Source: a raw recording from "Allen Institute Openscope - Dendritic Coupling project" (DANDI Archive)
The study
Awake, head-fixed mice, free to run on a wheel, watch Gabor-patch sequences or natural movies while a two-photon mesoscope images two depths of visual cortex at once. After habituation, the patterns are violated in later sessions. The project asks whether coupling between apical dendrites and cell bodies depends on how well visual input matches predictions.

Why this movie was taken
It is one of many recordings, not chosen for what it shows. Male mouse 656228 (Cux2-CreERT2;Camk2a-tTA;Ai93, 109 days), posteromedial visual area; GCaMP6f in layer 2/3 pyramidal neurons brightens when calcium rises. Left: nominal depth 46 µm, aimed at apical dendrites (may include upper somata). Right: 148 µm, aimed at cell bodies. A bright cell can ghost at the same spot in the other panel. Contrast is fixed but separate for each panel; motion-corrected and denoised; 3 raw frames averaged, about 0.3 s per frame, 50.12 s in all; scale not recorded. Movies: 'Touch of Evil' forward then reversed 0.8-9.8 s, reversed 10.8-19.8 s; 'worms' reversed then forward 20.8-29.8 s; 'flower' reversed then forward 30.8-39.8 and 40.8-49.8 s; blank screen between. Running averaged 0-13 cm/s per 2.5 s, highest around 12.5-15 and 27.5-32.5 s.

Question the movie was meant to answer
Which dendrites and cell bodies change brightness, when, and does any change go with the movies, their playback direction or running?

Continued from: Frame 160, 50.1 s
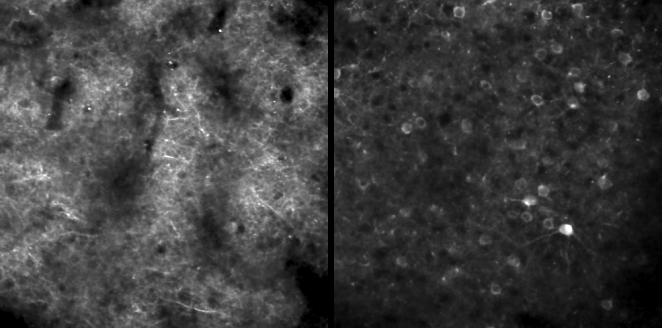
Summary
Layer 2/3 pyramidal cells load calcium when spikes or dendritic events open their channels; GCaMP6f reports each rise and its clearance. Here activity was sparse but organised: the same sets of branches fired together repeatedly. At least nine superficial segments spread across the plane lit together at 1.3, 24.0 and 30.6 s and mostly faded within about a second, as branches of one tuft would. Three segments at a field edge lit together strongly at 23.0, 33.1 and 35.6 s. A Y-shaped dendrite fired at 2.8, 12.9 and 32.8 s, joined at the first and last by a corner dendrite. Some signals lasted longer: the upper body stayed loaded for seconds in two bouts, a small deeper group fired for seconds around 8.8, 17 and 21.7 s, and deeper bead strings came and went. Most somata held steady, but the brightest deeper soma fired at 2.8-3.8 and 23.0 s, and its dendrites brightened at the end.

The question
Partly. The movie shows clearly which structures changed and when, but little ties them to movie, direction or running. The large superficial group fired just after one clip onset, mid-clip, and once on a blank screen, so movie content is not required; it did so at both slow and fast running. The deeper group also relit in a blank. Direction switches produced no consistent response. The exception is a deeper soma at the field edge, which brightened 1.4-2.0 s after the start of all five clips, weakly in the last, more regularly than expected by chance (about 2 in 10,000 when its timing was shuffled within clips). It was picked out from about forty active structures and also fired at 24.9 s, so it is a candidate, and a ten-second internal rhythm could mimic it. The Y-shaped dendrite and the trio shared this early timing in some clips but not in the repeated "flower". In another session from this field, the corner dendrite instead favoured about 8 s into clips, so no latency is conserved across days. Activity did not follow running speed reliably; published work in this area finds mixed, often negative, running effects (PMC8967903). Silent somata may still have spiked, since single spikes are often missed in this mouse line (PMC8060029).

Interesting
1. The large superficial group and the trio each fire as units. In another session from this field, recorded four days earlier, the same pieces again lit together. One tuft each is the simplest explanation, with coupled cells as the alternative; tuft-wide events dominate in layer 5 (PMC6974354). I am confident of the grouping, moderately so of one tuft. Dense volumetric tracing, or single-cell labelling with simultaneous soma imaging, would test it.

2. Beaded deeper processes fired in bouts at the start and around 9.5, 13-14, 17, 39-41 and 47 s, with a quiet stretch of almost twenty seconds between. They may be boutons on local axons whose parent fires in long bouts, or beaded dendrites. I am confident of the recurrence, less of the identity. Tracing, or a presynaptic marker with axon-targeted GCaMP, could decide.

3. A ring-shaped deeper soma brightened with the curved branch at 24.0 s but stayed silent when that branch fired at 1.3 s. It matched an oblique branch beside a vessel shadow better, at 24.0 and 31.5-32.2 s, and also in the earlier session. The corner dendrite outlasted the Y-shaped one twice, but each also fired alone, so they are probably different cells rather than branches clearing at different speeds. Confidence is low to moderate for the soma-oblique branch pair, moderate for separate cells. Tracing the trunk, stimulating the soma and correlating many trials after removing ghost signal would test both.

